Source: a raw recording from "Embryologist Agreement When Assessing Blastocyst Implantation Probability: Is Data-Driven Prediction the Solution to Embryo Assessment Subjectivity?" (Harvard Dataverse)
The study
Embryologists and a data-driven model graded videos of human IVF embryos for probability of implantation, and the study asks how well embryologists agree.

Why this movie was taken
It is one of 143 recordings, each of a single embryo, collected as material for grading and not chosen for a particular event. There are no treatment or control groups, and this embryo's grade and outcome are not given. One living embryo lies in a round culture microwell (EmbryoScope-type incubator, inferred); the large ring is the well wall. Grey is label-free transmitted light at one focal plane, with no fluorescent marker, so out-of-focus parts may be missed. There are 570 frames, about 15 min apart, from 1.3 to 143.8 h on the instrument's clock (zero inferred to be insemination): frame 100 = 26.0 h, 300 = 76.2 h, 500 = 126.3 h. Every source frame is kept. Pixel size, insemination method and culture conditions are unknown; no stimulus is recorded. Compressed video, corner labels blanked, shrunk to 360 px, not registered; abrupt whole-field shifts in position, focus or brightness are probably instrumental or from handling.

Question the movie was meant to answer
What can be seen of this embryo's development over the recording, and when, as a basis for judging it?

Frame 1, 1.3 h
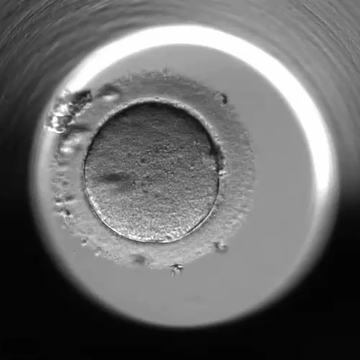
This is a single human egg at the very start of development, about an hour after the presumed time of insemination, and it is still one cell with no pronuclei visible. Its cytoplasm is finely granular and fills nearly all the space inside the zona pellucida, the thick glycoprotein coat that holds the early blastomeres together. Small cells or fragments cling to the zona, probably remnants of the cumulus-corona layer that nourished the oocyte. Because the egg is already largely stripped, sperm injection is more likely than conventional insemination, but this is a guess. A small irregularity between egg and zona, at one side, may be a polar body; a dark smudge overlaps the cytoplasm but may lie above or below the egg, which this single plane cannot settle.

In a fertilised human egg, sperm-triggered calcium oscillations normally release meiotic arrest, the second polar body is extruded within a few hours, and two pronuclei form and later break down before first cleavage at roughly a day. Early divisions run on maternal RNA and protein; the embryonic genome takes over around the four- to eight-cell stage, before compaction and blastocyst formation. The recording tests whether and when this egg passes those steps. Fertilisation itself is not yet demonstrated here.

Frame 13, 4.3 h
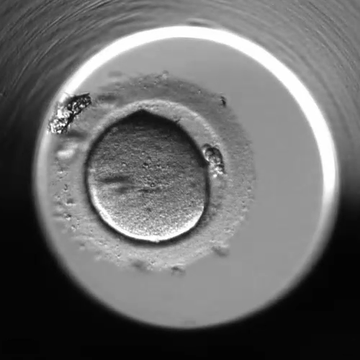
The egg is drawing back from the zona and opening a perivitelline space, a change consistent with activation but not proof of fertilisation. The cell still fills the zona at 1.8 h; from about 2.1 h a gap widens, mainly on the side bearing the irregularity, and by 4.3 h the egg is roughly a tenth narrower. In activated eggs, cortical granules empty into this space while the actin cortex contracts; fluid loss or ageing could also shrink the cell.

The gap reveals the irregularity as a lobed cluster, so it is probably the first polar body, fragmented and previously squashed against the egg. By 4.3 h a small smooth bud stands between this cluster and the egg surface. In other zygotes the second polar body appears on average 3.6–4.0 h into recording (PMC11989818), so extrusion may be starting here, but a lobe of the first polar body turning into view could look the same.

From 3.8 h the egg's outline rises into a peak, sharper by 4.3 h, and the surface between it and the polar body flattens. This may be a fertilisation cone, cortex reshaping during meiosis, or membrane still tethered to the zona; nothing has pinched off at the peak. No pronuclei are visible, and the smudge persists, still unidentified.

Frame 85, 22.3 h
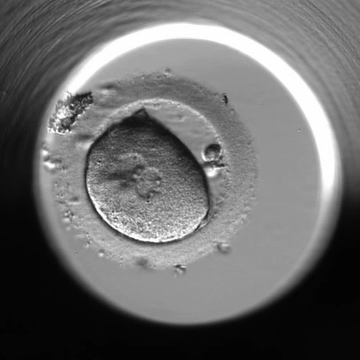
The egg has very probably been fertilised and is now a zygote with two pronuclei. At 22.3 h two round, granule-rimmed outlines lie side by side near its centre, the nearer one clearer. Each is about a fifth of the egg's width, plausible for a human pronucleus, and small bodies at their rims may be nucleolar precursors. In other zygotes, sperm-aster microtubules and dynein bring the pronuclei together while their DNA replicates. Here only a faint ring is suggested at 16.3 h, and the outlines resolve between about 21 and 21.6 h as the focus sharpens, so their formation and approach cannot be timed.

The smooth bud beside the fragmented polar body grows from 4.6 h and is a clear, rounded sphere by 7.1 h. This is probably the second polar body being extruded, which would complete meiosis, although a swelling fragment of the first could look similar.

The cortex is uneven and puckered on one flank between about 5.5 and 8 h, after which the egg settles into a pear shape by about 9 h and holds it. Its peak keeps a small tip to 22.3 h, which favours a zona tether over a transient fertilisation cone. Cleavage has not begun.

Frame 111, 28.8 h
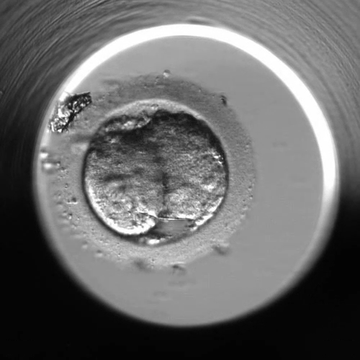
The zygote has entered its first mitosis and divided. Both pronuclei are still outlined at 23.3 h, with bright bodies, probably nucleolar precursors, where they meet. By 24.6 h only a faint outline and one such body remain, and by 24.8 h neither pronucleus is visible, which fits envelope breakdown as CDK1 activity rises, though a focus change may contribute.

In the same half hour, from 24.3 to 24.8 h, the peak shrinks and disappears and the cell rounds up, probably because mitotic cortical tension pulls its membrane free of the zona. A smooth single cell persists to 28.3 h while a spindle presumably forms unseen. Cytokinesis is then fast: the outline buckles on one side at 28.6 h, and by 28.8 h a furrow-like boundary separates at least two blastomeres. That is about 4 h after the pronuclei faded, somewhat longer than the 2.6–3.1 h average in other zygotes (PMC11989818). Ragged granular material lies at both ends of this boundary, probably fragments shed by an unstable cortex, so a third cell cannot be excluded.

The smudge stays put while the cell rounds and furrows around it, so it probably lies outside the egg.

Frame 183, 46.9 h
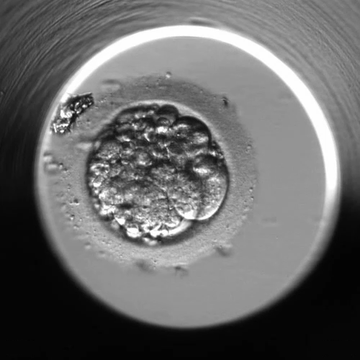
The embryo is cleaving irregularly and fragmenting heavily. The two-cell outline lasts barely an hour: one boundary separates two masses at 29.1 h, one of them already coarse and blebbed by 29.6 h, and by 30.8 h several unequal rounded bodies have replaced it. Human two-cell embryos usually wait about 10–12 h before dividing again, so this probably reflects a multipolar first mitosis, which can split a zygote directly into three cells (PMC5575028), or large fragments shed by an unstable cortex. Without visible nuclei, the two cannot be separated.

From 34.9 to 40.9 h the arrangement is nearly static: one large granular blastomere, two or three smaller cell-like bodies and scattered fragments, as expected in interphase. At 41.4–41.9 h a cell on the far side from the large blastomere loses its outline and many small bodies take its place; by 43.1 h the large blastomere's outline has gone too and new diagonal boundaries appear. At least one cell has probably divided, at a normal interval after first cleavage. By 46.9 h many small rounded bodies crowd the zona alongside a few larger cells. Fragmentation takes cytoplasm from the blastomeres, and a reliable cell count is not possible.

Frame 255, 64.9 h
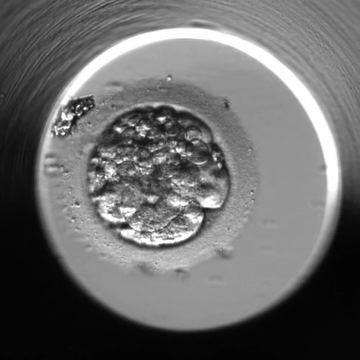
The embryo stays alive but passes slowly through this stage, with a long quiet phase and then an abrupt rearrangement. From 46.9 to 61.9 h the larger granular blastomeres opposite the fragment-rich side largely keep their places, consistent with a long interphase, although boundaries among the smaller bodies shift. Between 61.9 and 64.9 h that pattern breaks: the rounded cell at the edge is reshaped, a new cleft opens beside it, and a broad, smooth cell now lies along the zona below another granular cell. At least one blastomere has probably divided, but mitotic rounding or displacement could look similar.

If it is a division, it comes about 20 h after the probable round at 40.9–43.9 h. Human embryos often reach eight cells by 55–60 h, so this would be slow, perhaps from checkpoint delay or lost cytoplasm. Fragments still occupy much of the other half; smooth, thin-rimmed spheres there may be fragments or vacuoles. Compaction has not clearly begun, and genome activation cannot be judged.

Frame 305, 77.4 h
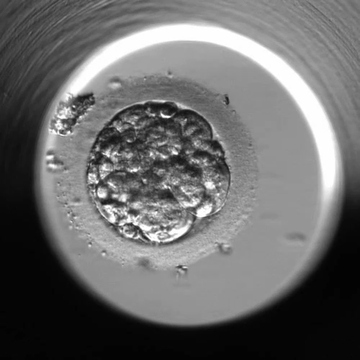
The blastomeres briefly draw together but do not hold it, and they remain individual cells. From 64.9 to 69.2 h the boundary between the broad cell along the zona and its granular neighbour disappears, leaving a more lobed mass. Division or cell spreading could do this, but a focus shift between 66.9 and 69.2 h makes new cells hard to count.

From about 71 h the borders among the cells away from the fragment-rich side blur, and by 72.7–73.9 h these cells share a smoother outline that has pulled back slightly from the zona, leaving small fragments outside. By 74.7 h separate lobes bulge out again, and the cleft between the two edge cells is still present at 77.4 h. This could be a first, weak attempt at compaction, with E-cadherin adhesion giving way to cortical tension, or mitotic rounding. In other embryos loosening and re-tightening are common (about 60% of morulae, PMC9883889), and since many compact at 80–90 h, lack of a lasting change is not yet a delay.

On the opposite side, a blastomere shows a round inclusion at 73.2 and 75.4 h that is no longer distinct at 77.4 h, either a nucleus or a vacuole. Fragments still crowd much of the embryo and probably limit cell-cell contact.

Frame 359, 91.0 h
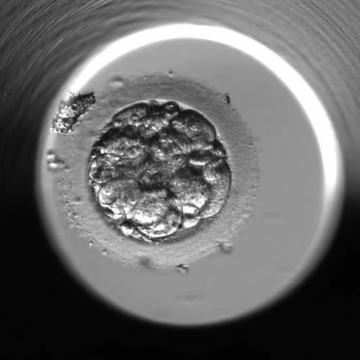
The embryo makes a stronger but still brief and partial attempt to compact. Through 81.9 h the cells mostly keep their places. By 84.2–86.4 h dark clefts separate several granular cells around the centre, so some have probably divided or rounded up, though a focus change could also sharpen these borders.

From about 87.4 h the cells on the side away from the first fragments pull back from the zona, and by 88.7–89.2 h they share a smoother, broader outline, up to a tenth narrower than at 86 h, with small fragments left outside it. Stronger E-cadherin adhesion and cortical actomyosin tension could do this. The change reverses quickly: borders reappear from 89.7 h, and by 91.0 h separate, bulging cells with deep clefts are visible there again, so adhesion probably weakened, or mitotic rounding loosened the contacts.

A round inclusion stands out in one blastomere at 86.4 h and a similar one is fainter at 88.7 h; it could be a nucleus or a vacuole. Compaction began at about 80 h on average in fully compacting embryos and 88 h in those that left cells out (PMC9883889), so this embryo is late, and no cavity is visible.

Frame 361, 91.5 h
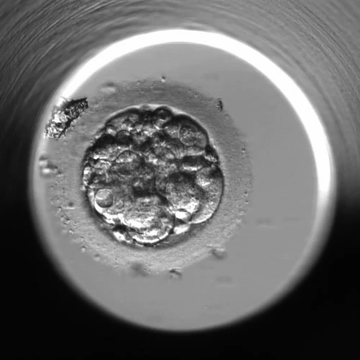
The blastomeres are still separate and uncompacted, and half an hour has brought little definite rearrangement: the bulging cells and the deep clefts between them persist, and no cavity has opened. No division can be identified.

The clearest change is in a blastomere against the zona, where a round inclusion, only faintly outlined at 91.0 h, becomes sharp-rimmed by 91.5 h. It is smooth and shows no obvious nucleolus, so a fluid-filled vacuole is somewhat more likely than a nucleus; an engulfed fragment is also possible. A second, oval and more granular outline emerges in a cell on the opposite side and could be an interphase nucleus, though its identity is uncertain. Because the field moved and internal texture changed throughout the embryo, a shift in focal plane probably revealed both, so neither can be said to have formed now. If the first is a vacuole, it occupies cytoplasm that the cell would otherwise use for spreading and adhesion.

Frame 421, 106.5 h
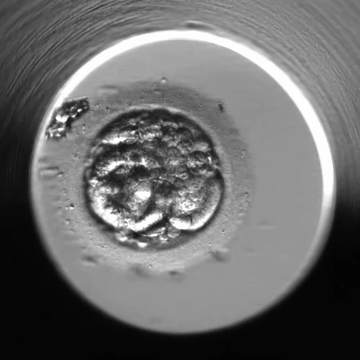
The embryo is now probably compacting, late and only partly, and this time the change lasts. By 94.0 h the bulging cells on the side away from the first fragments share one broad, smooth outline, and from 94.0 to 104.0 h most of their boundaries stay blurred while small bodies lie outside, against the zona; the mass is about 4% narrower at 98 h than at 93 h. E-cadherin contacts and cortical actomyosin tension probably flatten the blastomeres together, making the 88.7 h episode look like a failed attempt. One notch still splits the mass into two lobes, and on the opposite side many small spheres stay separate, so fragments, and perhaps some cells, are left out.

The round inclusion can be followed to about 98 h, and a rounded body near its place to about 101.5 h. That somewhat favours a vacuole or an engulfed fragment over a nucleus, though a focus shift by 99.0 h makes the later identity uncertain.

By 106.5 h the larger lobe shows a bright central patch beneath a thin curved line, with new dark relief around it. Fluid pumped between cells could begin a cavity this way, but a vacuole or refraction by a curved cell could look similar, so cavitation is not established.

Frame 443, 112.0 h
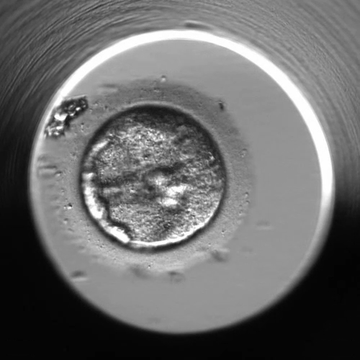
The embryo has probably begun cavitating and is swelling against the zona, an early-blastocyst transition. Little changes to 108.2 h. From 109.2 h the two lobes round out and press together: their notch becomes shallow by 110.2 h, a small remnant at 111.0 h, and is gone by 112.0 h. The mass then fills the zona, and the outline is roughly 4% wider. Outer cells probably pump sodium with Na⁺/K⁺-ATPase, drawing in water behind tight junctions, and the resulting pressure stretches them over the surface, so individual borders give way to a finely granular sheet.

Material outside the mass is squeezed into a thin, uneven rim along one side of the zona; it is probably excluded fragments, perhaps with some cells. The small spheres opposite also fade, either compressed or covered.

This supports fluid entry as suspected at 106.5 h, but no clear cavity or inner cell mass is visible. Swelling of dying cells could look similar; the smooth, progressive sealing favours cavitation.

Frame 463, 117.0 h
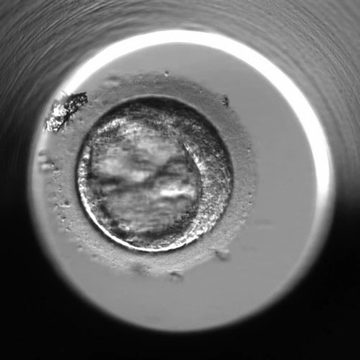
The embryo is now a blastocyst with a clear, expanding cavity, which confirms the cavitation suspected at 112.0 h. It first gives way, though, and suddenly. Within a quarter of an hour, between 113.0 and 113.2 h, the smooth mass becomes furrowed, pulls in from the zona on the fragment side and narrows by about 4%. Focus looks steady, so this is probably a brief partial collapse: a tight-junction seal leaks fluid and cortical actomyosin contracts. Dividing outer cells loosening their contacts could contribute.

Recovery is quick. A rounded cavity outline emerges at 114.0–114.5 h, with cells or fragments still protruding into its edge, and it smooths and enlarges to roughly two-thirds of the embryo's width by 117.0 h. The embryo widens about 6–8% beyond its 112.0 h size and the zona appears to thin, as expected if a resealed trophectoderm pumps ions and water inward.

The wall is thin on the fragment side, where the excluded material flattens, but forms a thick granular crescent opposite. That crescent may include inner cell mass or simply unstretched trophectoderm; no compact inner cell mass can be identified.

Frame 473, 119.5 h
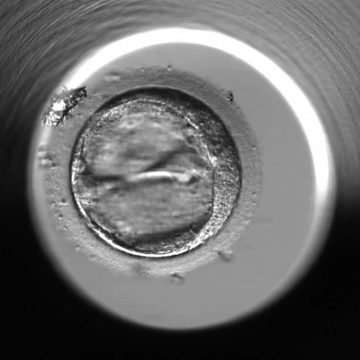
The blastocyst is expanding fast without another collapse. It widens about 9% in 2.5 h, roughly 30% more volume if spherical, and the zona thins around it. Continued ion pumping by a well-sealed trophectoderm probably draws in water. The cavity now spans about three-quarters of the embryo's width, and most cells bulging into its edge on the fragment side have flattened.

On the thick-walled side, a wedge of cells still juts into the cavity at 118.3 h. By 118.8 h its edge is drawn into a thin, straight line, and at 119.0 h a gap lies behind it, leaving a taut bridge. By 119.5 h the bridge is no longer distinct and the cavity edge is rounder. A cell contact or cytoplasmic string probably stretched, then let go or retracted, though it may have left focus.

The granular crescent thins slightly, suggesting at least part is stretching trophectoderm. The ridge sharpening across the cavity may be a fold or cell border above or below; a compact inner cell mass remains unidentified.

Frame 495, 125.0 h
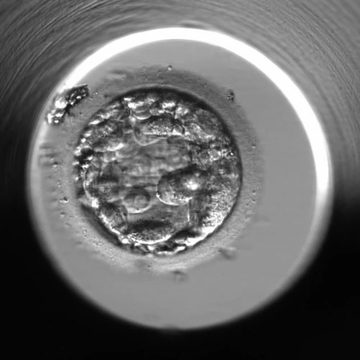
The blastocyst reaches a peak of expansion and then collapses in sudden steps. It widens about 9% further to 122.3 h as the zona and thick wall thin, so the granular crescent was at least partly stretchable trophectoderm. It slips about 2% at 123.0 h and partly recovers, drops about 5% between 123.7 and 124.0 h as wall cells round up, smooths again by 124.3 h without regaining its size, and drops about 5% more by 125.0 h. It is then about 12% below its peak width, roughly a third of its volume if spherical. A tight-junction leak, perhaps through overstretched or dividing cells, probably released blastocoel fluid, and actomyosin then contracted the unloaded wall; the smooth pause suggests the seal briefly held again. At 125.0 h the once-flat cells bulge as rounded, granular bodies and pull back from the zona on the fragment side; some cavity remains. Blebbing of dying cells could look similar, so re-expansion will be the test.

Taut threads near the thick-walled side at 124.0 and 125.0 h are probably cytoplasmic strings or stretched contacts. The ridge retreats toward that wall during expansion; by 125.0 h a rounded cell cluster projects there. It is a candidate inner cell mass, but could be contracted trophectoderm. A separate vesicle-like body over the cavity is unidentified.

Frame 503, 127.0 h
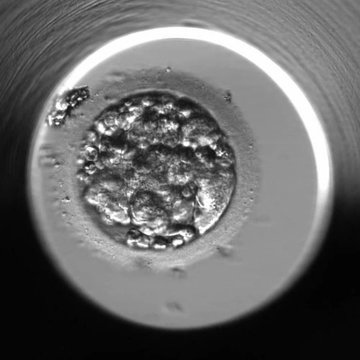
The blastocyst's collapse becomes nearly complete, with no re-expansion yet. The open cavity seen at 125.3 h is largely replaced by crowded, rounded granular cells by 125.8 h, and the embryo has narrowed by about 4% since 125.0 h. From about 126.2 to 126.8 h the outer cells flatten and lie smoother against the zona without the embryo widening, perhaps a weak reseal, but at 127.0 h they abruptly bulge and pull away again. The embryo ends roughly 15% below its peak width. Most blastocoel fluid has probably leaked out, leaving contractile trophectoderm to fold inward.

Small clear pockets beside the thick-walled side persist to 126.8 h, crossed or edged at first by thin strands, probably stretched contacts; by 127.0 h little open space is visible. The renewed retreat leaves a gap from the zona on the fragment side and small excluded bodies outside.

The candidate inner cell mass at 125.0 h now looks more like a single rounded cell or bleb. A broad granular mass remains against the zona nearby, possibly inner cell mass or contracted trophectoderm. Degeneration is not excluded.

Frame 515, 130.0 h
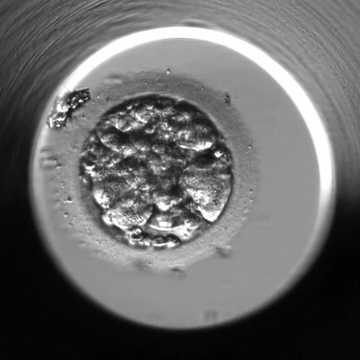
The blastocyst stays collapsed and keeps tightening slowly, with no re-expansion in the nearly seven hours since it began shrinking. It narrows by roughly another 4–5%, gradually, and no open cavity returns. A leaking trophectoderm seal, weak ion pumping or sustained actomyosin contraction could each prevent refilling. Other human blastocysts can take hours to recover, so this is worrying but not proof of failure.

The broad granular mass against the zona becomes a distinct lobe: a dark cleft opens on one side by 127.5 h and persists, and its inner edge rounds up by 130.0 h. It could be inner cell mass, but its smooth outline and few internal borders also fit one or a few large, poorly integrated cells or contracted trophectoderm.

Elsewhere, small rounded bodies are replaced by broader bulging cells by 129.0–130.0 h. This continued reshaping suggests some cells are alive, though blebbing in dying cells and focus changes could contribute.

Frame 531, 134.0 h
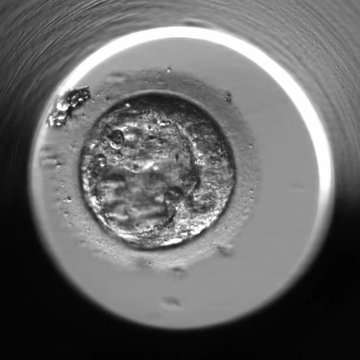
The blastocyst is re-expanding, passing the test set at 125.0 h: enough trophectoderm is alive and sealed to hold fluid again, so wholesale degeneration is now unlikely. Its cells stay rounded and crowded to 131.3 h. At 132.0–132.8 h they begin to flatten, and angular spaces, probably small fluid pockets, open between them. The fast phase follows: by 133.3 h the clefts are gone and the outer cells form a smooth sheet against the zona, and by 134.0 h a cavity edge curves across about two-thirds of the embryo. Renewed ion pumping behind repaired tight junctions probably merged the pockets. The embryo is only 2–3% wider than at 130.0 h, well below its peak, so the early refilling mostly unfolds the wall.

The distinct lobe loses its cleft and blends into the granular crescent by 133.3 h, which favours contracted trophectoderm over poorly integrated cells, but inner cell mass remains possible within the crescent. Small round bodies near the cavity edge are probably fragments or excluded cells.

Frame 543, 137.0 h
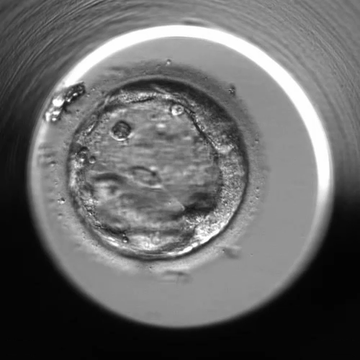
The blastocyst is refilling quickly and steadily, confirming that its trophectoderm can again seal and pump. It widens about 16% in three hours without a pause, roughly 55% more volume if spherical, and approaches but probably does not exceed its 122.3 h peak. The zona thins around it, with no breach visible.

The wall stretches unevenly. The thick granular crescent still has rounded cells bulging inward at 135.5 h; by 136.0 h most have flattened or left focus, and the crescent is thinner by 137.0 h, so much of it is stretchable trophectoderm. A small dark cluster stays at one end, too small and ill-defined to call an inner cell mass.

From 136.0 h a thin, straight thread links this cluster to the ridge across the cavity and lengthens to 137.0 h, probably a cytoplasmic string or cell contact under tension. The ridge and its adjoining oval outline may be the border and nuclear bulge of a flattened trophectoderm cell. A granular sphere persists, probably an excluded cell or fragment.

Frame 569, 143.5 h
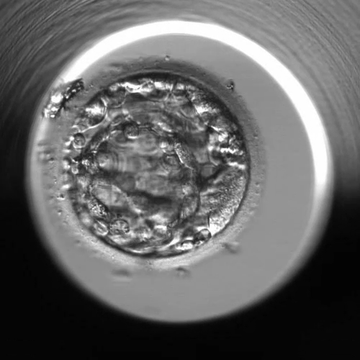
The blastocyst expands to its largest size yet, with one small contraction on the way, then collapses again within a quarter of an hour. Between 138.3 and 138.8 h it narrows by about 3–5% and the thick wall buckles inward, but the cavity stays open and the lost width is regained by about 140.5 h, so any leak sealed quickly. By 143.0 h it is roughly 11–12% wider than at 137.0 h and past its 122.3 h peak, while the granular crescent and zona thin. By 143.3 h rounded, granular cells and vesicles crowd the space between cavity and zona, and at 143.5 h the embryo is about 8–10% narrower, with the cavity spanning only about half to two-thirds of its width. A tight-junction leak under high pressure, followed by actomyosin contraction, is most likely. Blebbing in dying cells may contribute, and too little recording remains to test recovery.

From about 138.3 h the ridge and thread form one taut band between opposite walls, which stays until 143.0 h and is slack and only partly traceable at 143.3–143.5 h. It is therefore more likely a cellular bridge or trophectoderm fold than simply a flattened cell's border and nucleus.

No compact inner cell mass is identifiable. I see no hatching, although the zona is hard to trace on the fragment side.

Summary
A human egg becomes a blastocyst by dividing without growth, sealing its outer cells and pumping fluid inward. This one withdrew from the zona by 4.3 h, probably extruded its second polar body between 4.3 and 7.1 h, and was very probably fertilised, showing two pronuclei at 22.3 h. The pronuclei were gone by 24.8 h, and the first furrow was visible at 28.8 h. By 30.8 h several unequal bodies were present, so cleavage was irregular and fragmentation soon became heavy. Later divisions looked slow, with probable rounds at 41.4–43.9 h and 61.9–64.9 h. Brief drawing together at 72–74 h and 87–90 h failed; partial compaction, probably through E-cadherin adhesion and cortical tension, held from about 94 h. The outer cells sealed over the surface by 112.0 h, leaked briefly at 113.2 h, and a clear cavity was enlarging by 117.0 h, presumably driven by Na⁺/K⁺-ATPase. The blastocyst peaked at 122.3 h, collapsed in steps from 123.0 to 127.0 h, tightened further to 130 h, refilled from 132–134 h, dipped at 138.5 h, reached its largest size at 143.0 h and collapsed again by 143.3 h. Its trophectoderm could therefore seal, leak and reseal.

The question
The movie answers the question partly. It shows major stages clearly enough to date: probable pronuclei (22.3 h), first cleavage (28.3–28.8 h), fragmentation (from about 30 h; heavy by 46.9 h), an expanded blastocyst (117.0–122.3 h), collapse (124.0–127.0 h) and recovery (133.3–143.0 h). Early fragmentation, irregular cleavage, and late, partial compaction count against this embryo. Repeated collapse may too: in one series of biopsied blastocysts, two or more collapses after full blastocyst formation went with more aneuploidy (PMC11247853). Blastocyst formation and re-expansion show living, working trophectoderm. Pronuclear formation, cell counts and compaction onset are uncertain in one focal plane crowded by fragments. No compact inner cell mass is identifiable, and recovery from the last collapse is untested. Chromosome content and implantation cannot be judged from these images.

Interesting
First, several bodies appeared within about two hours of the first furrow. This could mean a multipolar first mitosis, or just large fragments; I am unsure which. Imaging live-labelled chromosomes and spindles in donated research zygotes with similar cleavage, then sequencing single cells, would separate them.

Second, small bodies stayed outside the mass as it compacted, and some remained against the zona at 127.0 h. The embryo may exclude fragments or abnormal cells; in other embryos, most excluded cells that could be typed had lost chromosomes (PMC5575028). I am fairly confident about exclusion, but not about what was excluded. DNA staining and sequencing of the excluded bodies against the blastocyst would test this.

Third, most drops in size came within a quarter of an hour: small ones at 113.2, 123.0 and 138.5 h, larger ones at 124.0, 125.0 and 143.3 h. The two large collapses followed peak expansion, which suggests overstretched junctions, but the embryo was about a fifth narrower at 113.2 h, so one fixed size limit cannot explain every leak. A taut band spanning the cavity from 138.3 h went slack with the last collapse and may be a cellular bridge or fold. The stepwise pattern is clear, the cause a guess. Pressure measurement with a fluid tracer, and z-stacks with membrane, actin and ZO-1 labels, could test both.

